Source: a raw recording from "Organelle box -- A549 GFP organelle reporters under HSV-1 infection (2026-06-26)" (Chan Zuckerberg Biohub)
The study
Live A549 human lung adenocarcinoma cells, each well carrying one GFP-tagged organelle marker (NPM1, H2BC21, SLC3A2, ACTB, G3BP1 or CLTA), are left uninfected or infected with mCherry-tagged herpes simplex virus 1 (HSV-1) at MOI 3 and filmed on a spinning-disk confocal.

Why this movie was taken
It is one of 32 infected fields (wells B6, C6) with the CLTA marker; 9 uninfected fields (well A6) are the control. The collection samples organelle reporters with and without infection; this field was not chosen for what it shows. Top left: GFP-CLTA, a marker for clathrin-coated vesicles (maximum projection, which may not span the full cell depth). Top right: label-free phase reconstructed from brightfield, one plane. Bottom left: virus mCherry, reporting infected cells, one plane. Bottom right: Hoechst (DNA), one plane. Seven frames, at 0, 3, 6, 9, 12, 15 and 18 h after virus addition; 0.352 µm per pixel. Fluorescence has fixed contrast and gamma 0.7, and the brightest parts can saturate. No bleaching, drift or focus correction. Cells can move, divide or detach unseen between frames.

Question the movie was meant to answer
Do the clathrin reporter's distribution, cell shape, nuclear DNA staining and viral mCherry signal change over 18 h after virus addition, and if so when and in which cells?

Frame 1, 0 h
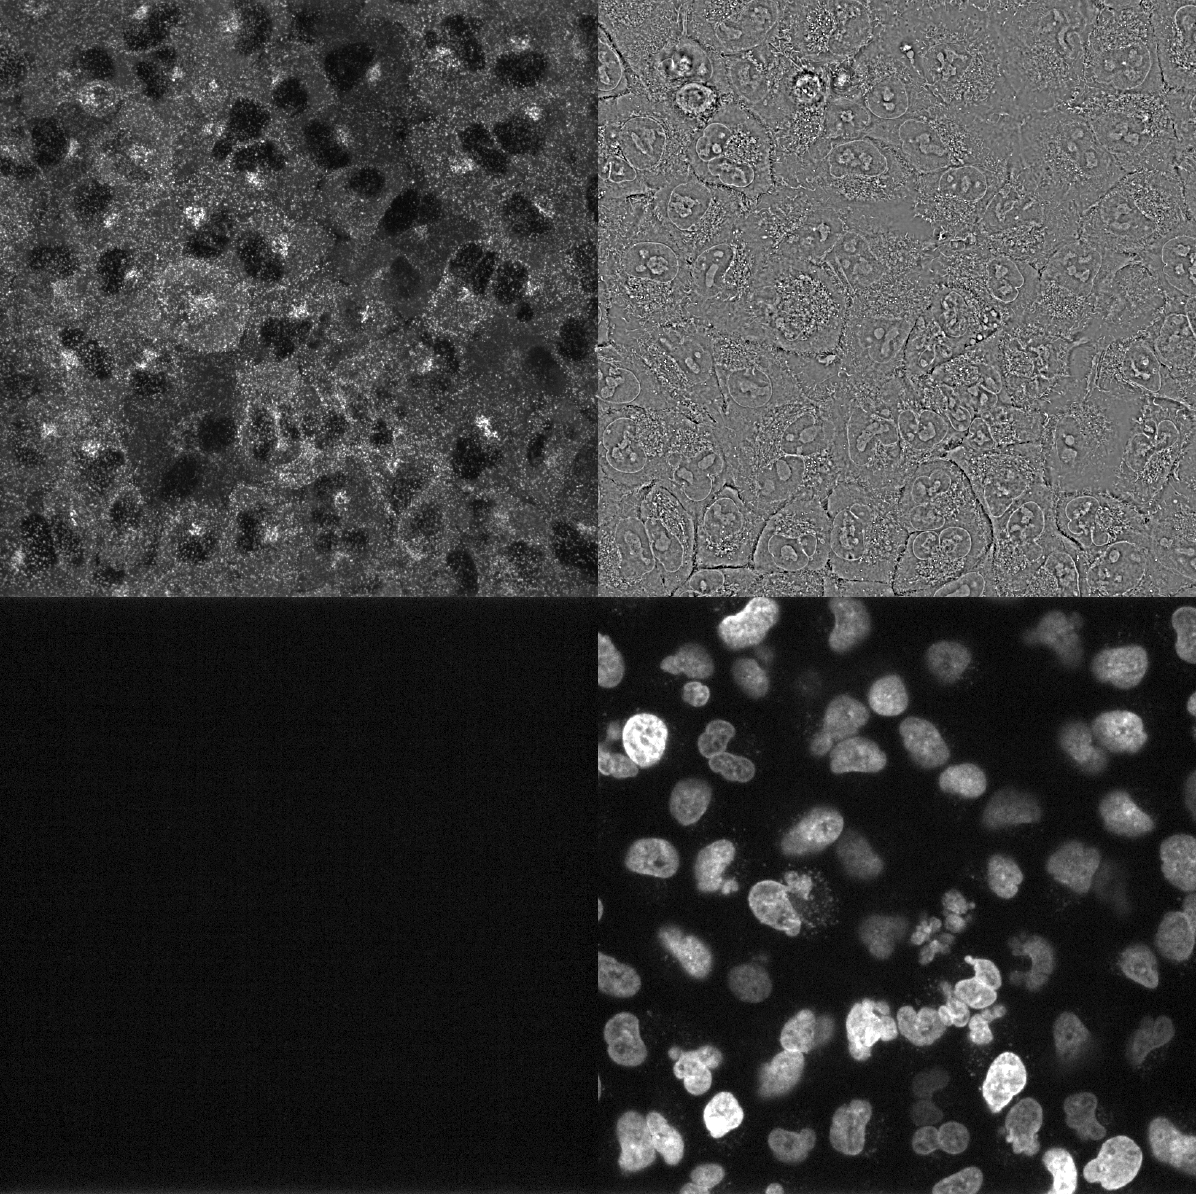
These A549 cells form a nearly confluent, flattened epithelial sheet in which clathrin is actively sorting membrane cargo. Clathrin light chain A belongs to the triskelia that coat budding vesicles, both at the plasma membrane during endocytosis and at the trans-Golgi network and endosomes. GFP-CLTA shows this division of labour: fine puncta are scattered through each cell, probably coated pits and vesicles, while a brighter cluster sits beside many nuclei, where the trans-Golgi and recycling endosomes usually lie. Nuclei exclude the marker; puncta lying over some of them fit coats above or below the nucleus, merged by the projection. A few cells carry only a weak, diffuse signal, so reporter expression varies.

HSV-1 is known to deliver its genome to the nucleus, replicate there, reorganise chromatin, and later use Golgi and endosomal membranes for envelopment. The experiment asks whether that programme disturbs clathrin, cell shape and DNA.

At 0 h no cell shows viral mCherry, as expected before viral gene expression; this does not tell us whether virions have bound or entered. Most cells are spread, with distinct nucleoli. Several nuclei are already lobed or fragmented, and a few cells are rounded, so these abnormalities predate any detectable infection and cannot later be credited to HSV-1 alone.

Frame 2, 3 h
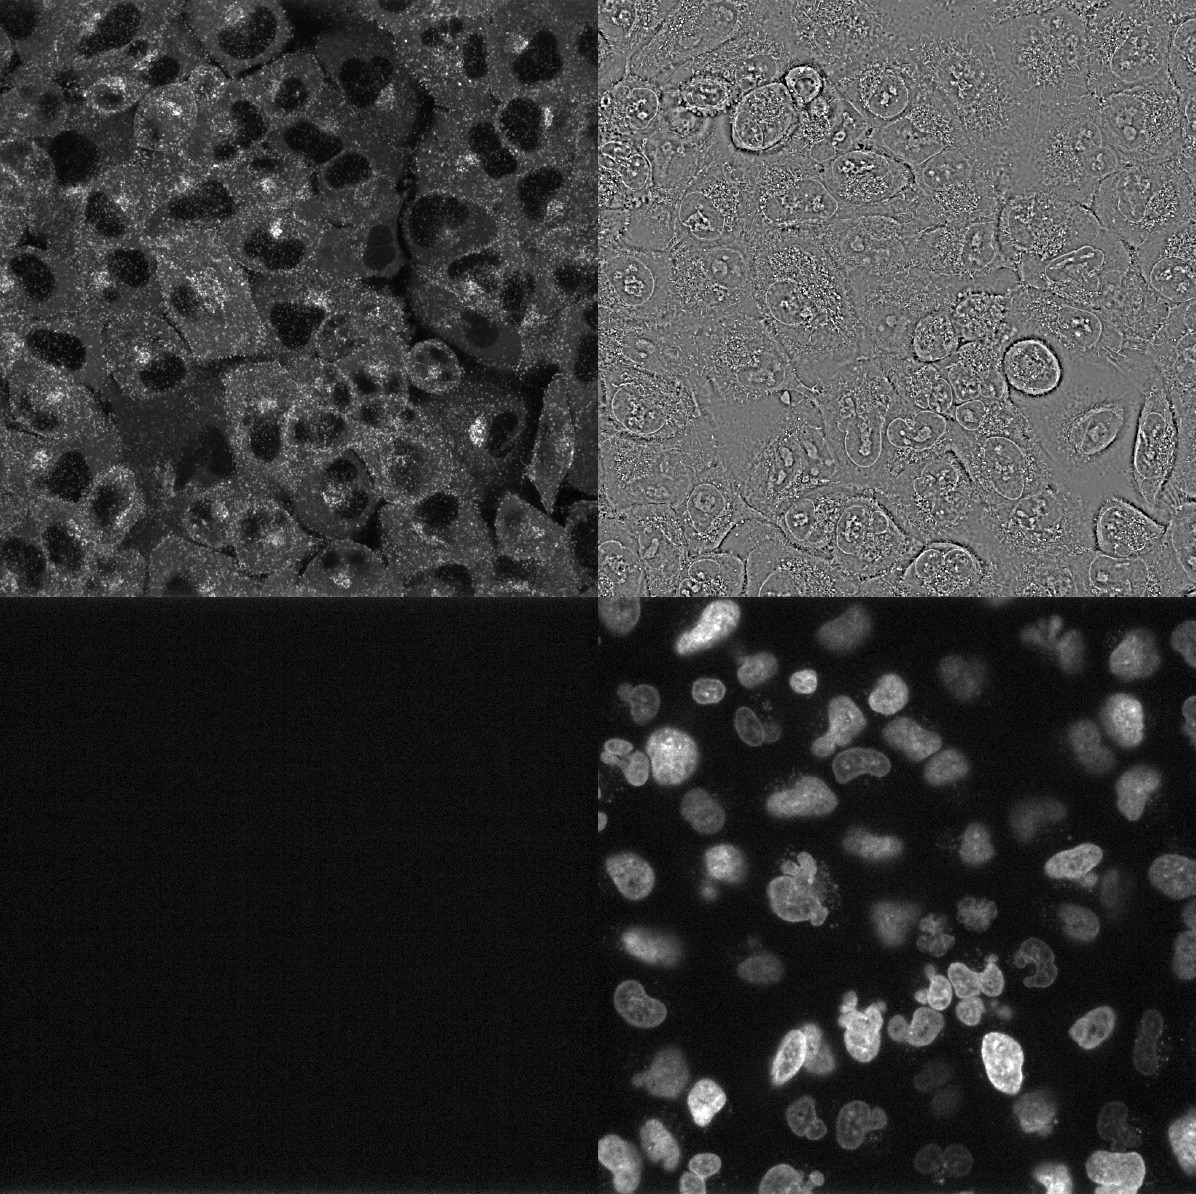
The sheet begins to loosen before any cell makes detectable viral mCherry. Dark gaps in GFP-CLTA now separate neighbours where cytoplasm looked continuous, and phase shows more sharply edged cells, including a spindle-shaped one. One previously flat cell has rounded up; its C-shaped nucleus was already present at 0 h and shows no condensed chromosomes, so this is not mitotic rounding. Weakening adhesion and cortical contraction probably drive this change. HSV-1 is known to begin early gene expression and cytoskeletal disruption around this time, but ordinary motility or stress could do the same, and the dark mCherry channel does not settle which.

Clathrin still forms scattered puncta and juxtanuclear clusters, so its trafficking compartments persist. Far fewer puncta overlie nuclei, perhaps because cells have thickened, though a focus shift that leaves out the basal surface would look the same. Many nuclei keep their shape, and lobed ones persist without general chromatin collapse.

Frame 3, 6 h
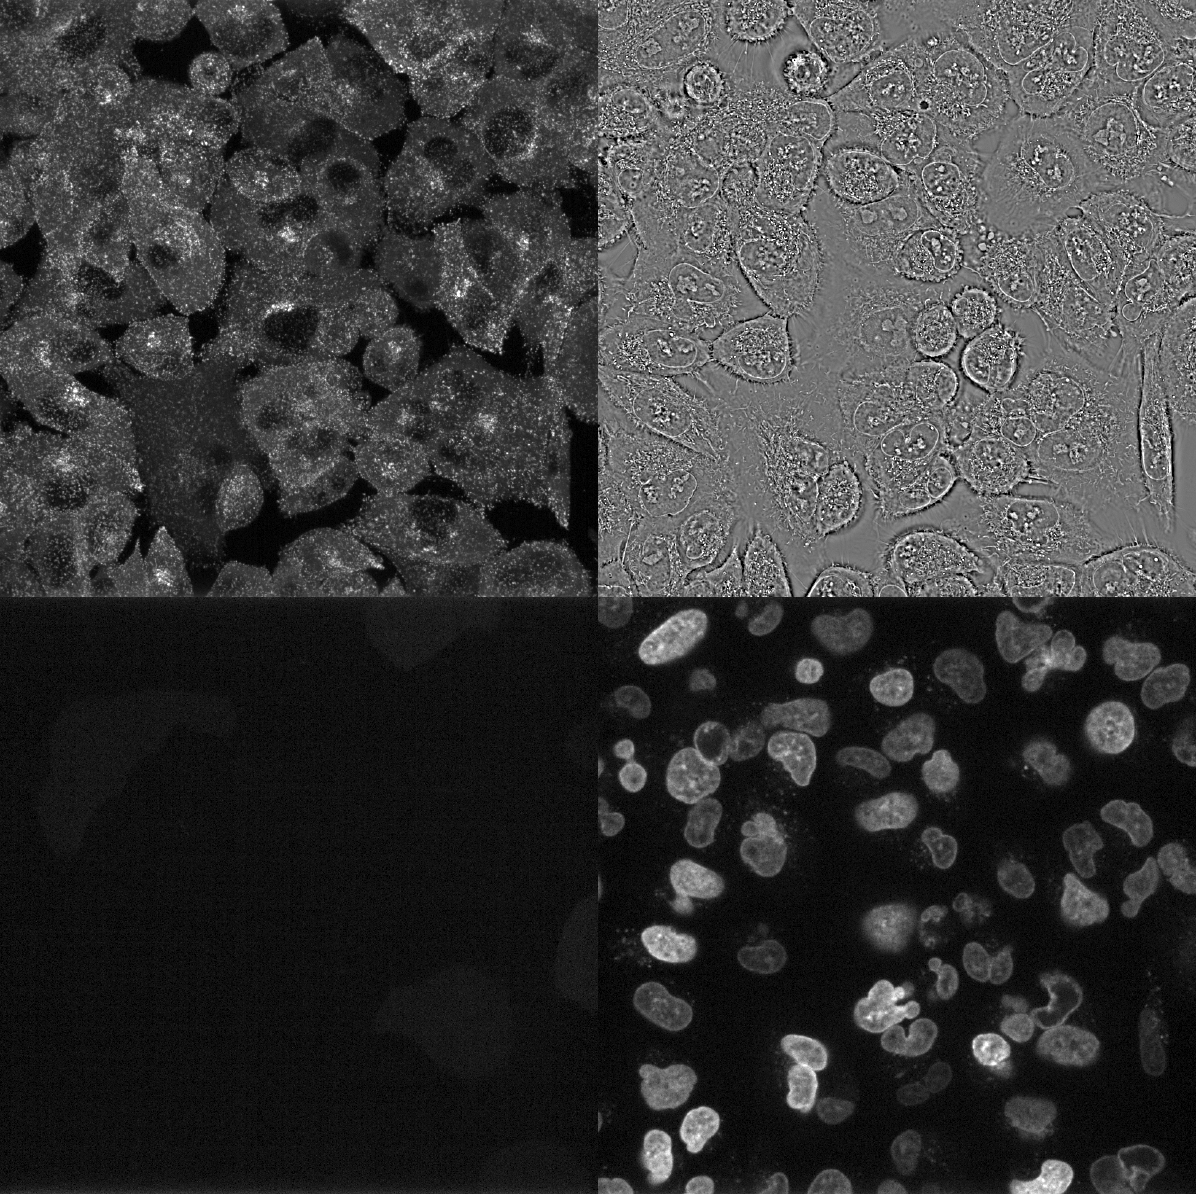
HSV-1 gene expression has now become detectable in a minority of cells: faint, diffuse viral mCherry fills a few cell-shaped areas, while most of the sheet stays dark. Cells are probably at different stages, though dark ones may be infected below detection.

In at least three of these areas, one nucleus now looks hollow, its DNA pressed into a thin rim. HSV-1 replication compartments are known to expand inside the nucleus and push host chromatin outward, so this is probably margination. Neighbouring nuclei within the same areas keep filled DNA; multinucleate or overlapping cells could explain that.

The sheet keeps retracting. Clathrin-free gaps have widened, and phase shows contracted cells with fringed borders and thin retraction fibres, including cells without mCherry, so infection is not established as the sole cause.

Clathrin puncta and juxtanuclear clusters persist. Puncta again cover many nuclei, so their loss at 3 h was more likely a sampling or focus effect than cell thickening.

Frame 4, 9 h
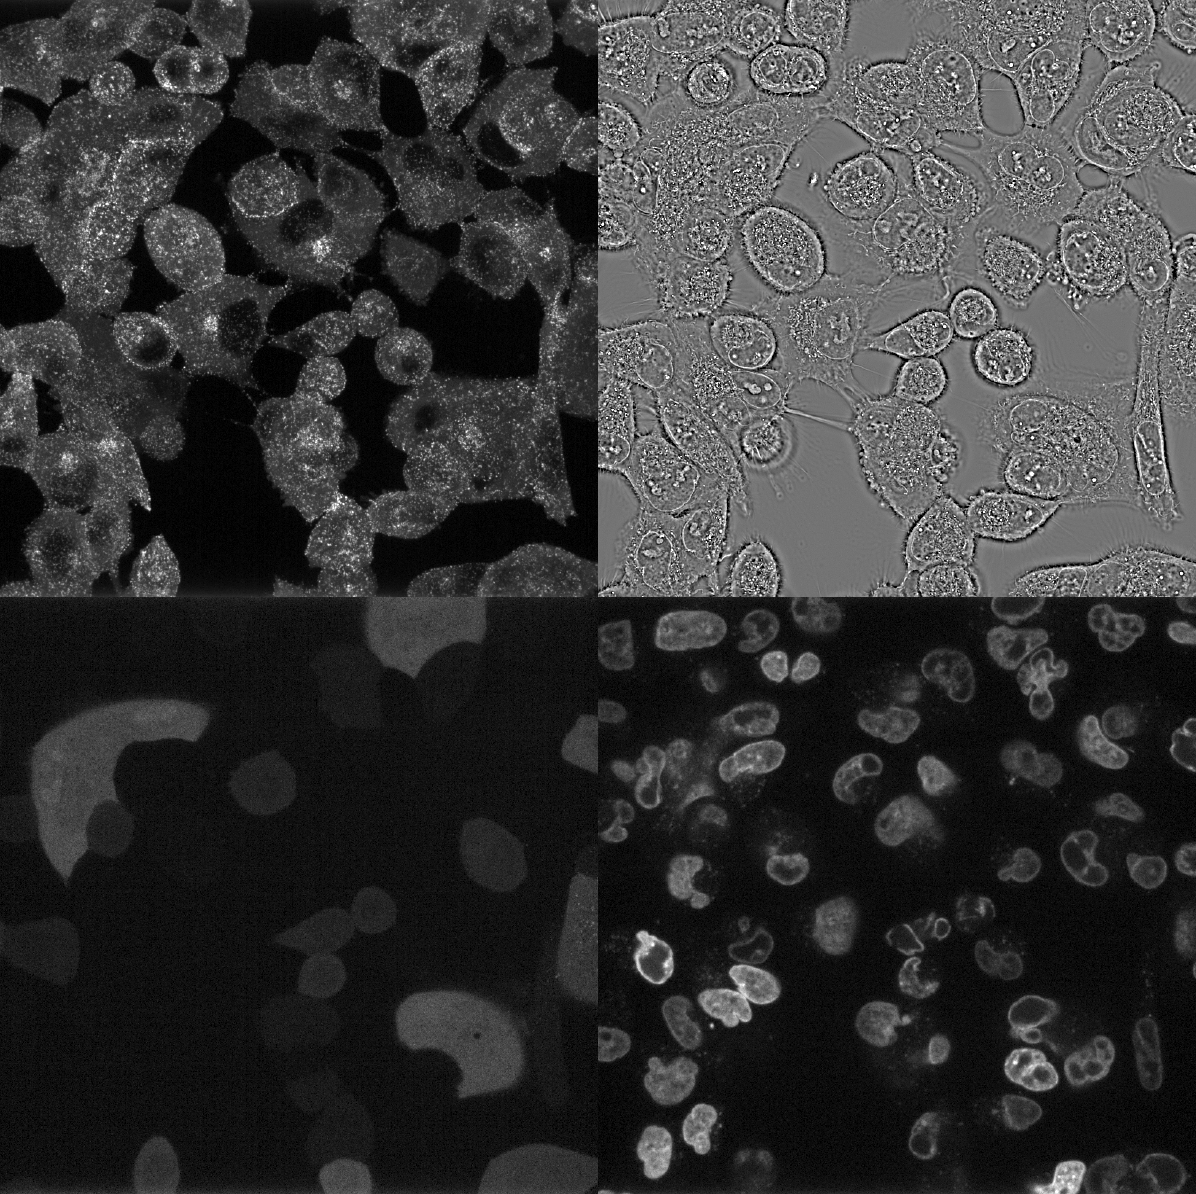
HSV-1 gene expression has risen sharply and become detectable in many more cells. The areas first positive at 6 h now carry much stronger, mostly diffuse viral mCherry, and at least ten others have appeared at weaker levels. This spread of intensities probably reflects staggered entry or expression, although new infections cannot be excluded. The first foci of viral product also appear, as small faint specks in a positive cell at the right edge of the field.

Nuclear remodelling has advanced too. Many nuclei now hold one or several round DNA-poor voids edged by thin Hoechst rims, consistent with replication compartments growing and merging. In one strongly positive area, a companion nucleus that was probably filled at 6 h now has multiple voids, so margination reaches nuclei asynchronously. A void-filled nucleus lies in an mCherry-dark notch beside it, so reporter darkness does not prove absence of infection.

Cells have contracted sharply: open gaps grow from about 6% of the field at 6 h to a quarter of it, crossed by taut retraction fibres, including one long tether. Clathrin puncta persist throughout, and juxtanuclear clusters remain in several cells, even strongly positive ones, but fewer compact clusters stand out. Their membranes may be starting to disperse, though cell rounding could also hide them.

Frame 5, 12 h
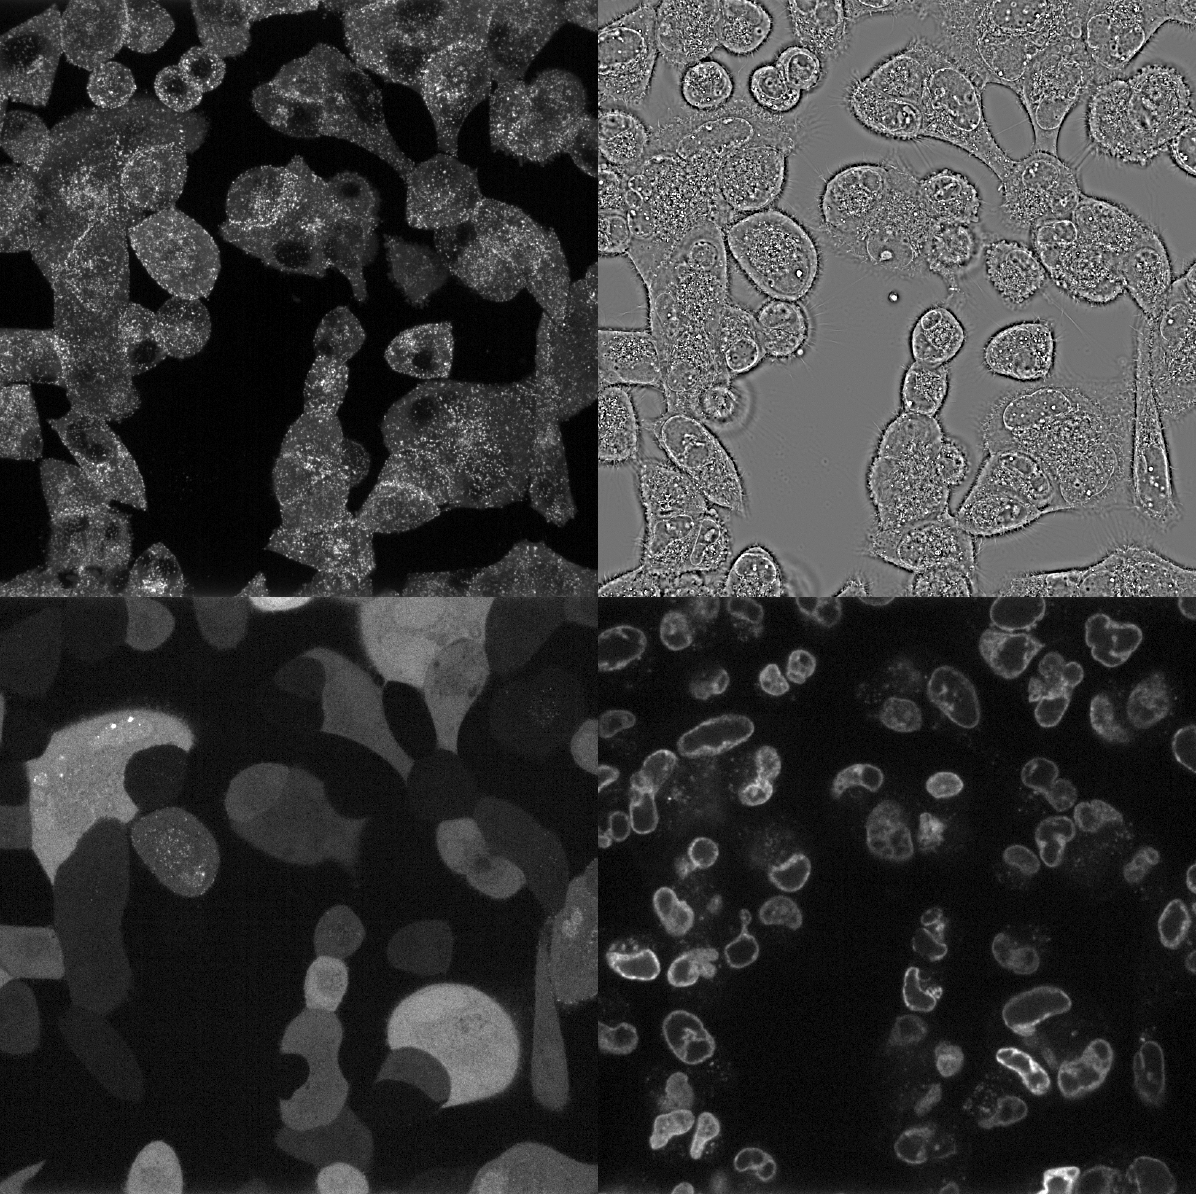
HSV-1 gene expression now reaches most cells. The earliest positive cells have brightened further, and many that were dark at 9 h now carry weak to moderate diffuse viral mCherry. Sharp steps in intensity between touching cells fit each running its own infection schedule.

Foci of viral product become prominent and appear in more cells. In the strong crescent-shaped cell, a few bright ones lie over nuclei, while a weakly positive oval cell holds many small ones. They may be assemblies of tagged viral protein or particles, but this reporter alone cannot tell.

Many nuclei have become smooth, nearly empty rings with Hoechst confined to the rim, as expected if replication compartments have merged to fill the nucleus.

The loosening of clathrin's compact juxtanuclear clusters is now clear: several have given way to coarse, scattered puncta, including in the broad, strongly positive cell beside the dark notch. The crescent-shaped cell still has a loose central cluster, so the change does not simply follow mCherry level. HSV-1 is known to fragment and disperse the Golgi in epithelial cell lines (reviewed in PMC5572415), a likely cause, though rounding could contribute. Gaps widen to about a third of the field, and one spread cell has retracted or detached.

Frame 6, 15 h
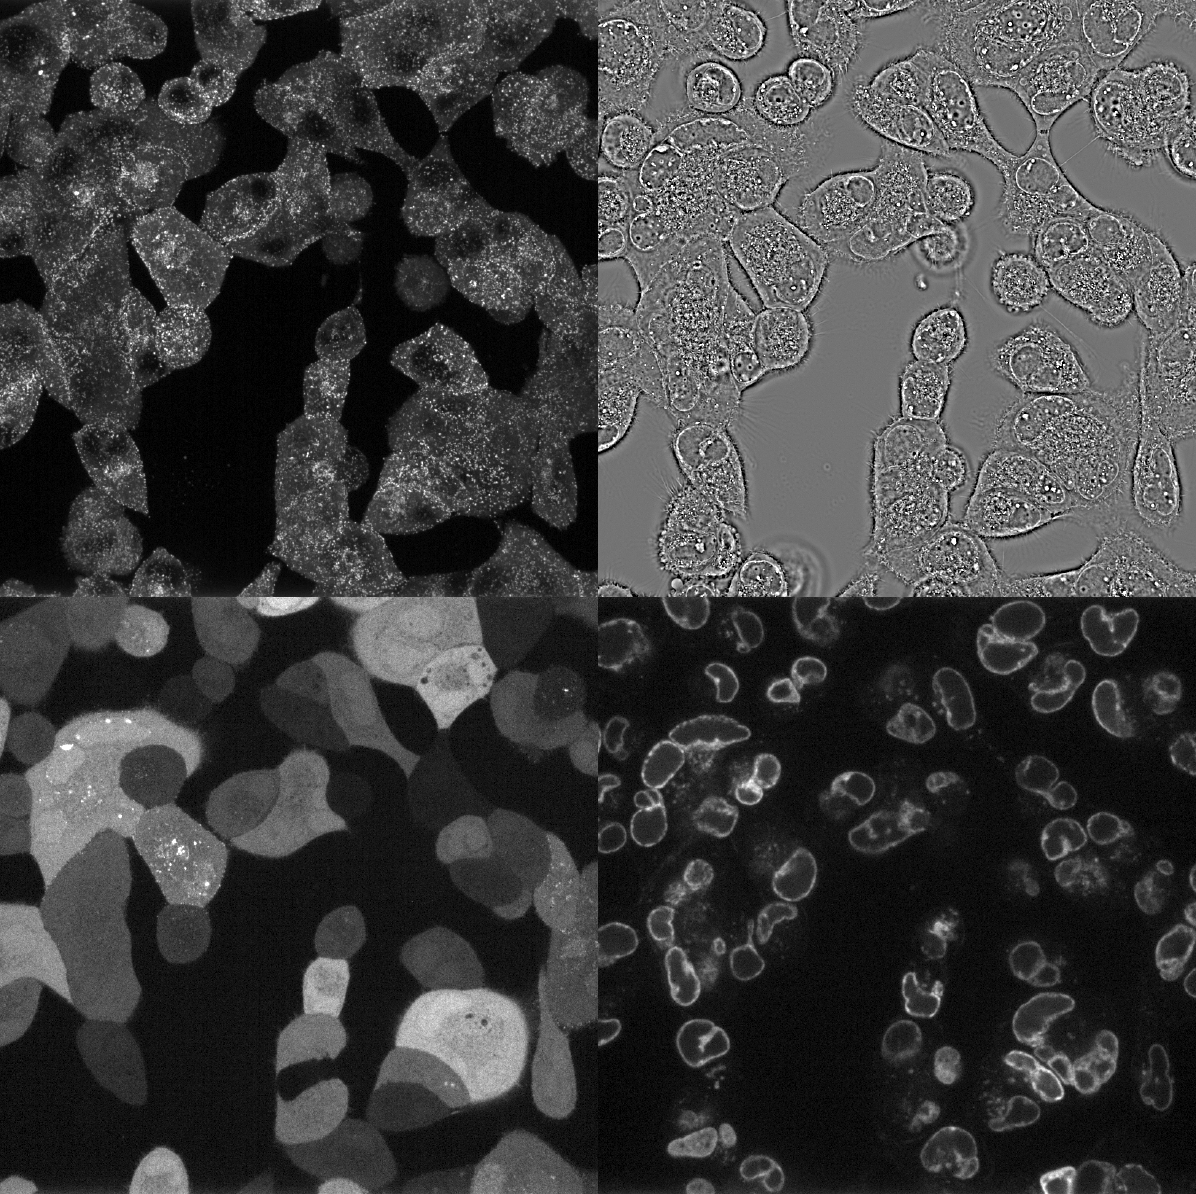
HSV-1 gene expression keeps rising, and tagged viral product is now gathering in the cytoplasm. Diffuse mCherry has brightened in most positive cells. The oval cell's many small foci have become fewer, larger and clustered near its centre, roughly where its clathrin puncta are densest. The crescent-shaped cell has gained cytoplasmic foci besides those over its nuclei. Envelopment at Golgi or endosomal membranes could produce this, though protein aggregates would look similar.

Round mCherry-free holes have become conspicuous in a strongly positive cell near the top, probably vacuoles or lipid droplets that exclude viral protein.

More nuclei are Hoechst-rimmed rings. Clathrin puncta remain widely scattered in the well-spread lower-right cell, so rounding alone does not explain that pattern.

Retraction is not one-way: the oval cell has flattened and met neighbours, and a small triangular cell has spread. An mCherry-dark cell has meanwhile rounded up, so cell shape does not simply track reporter level.

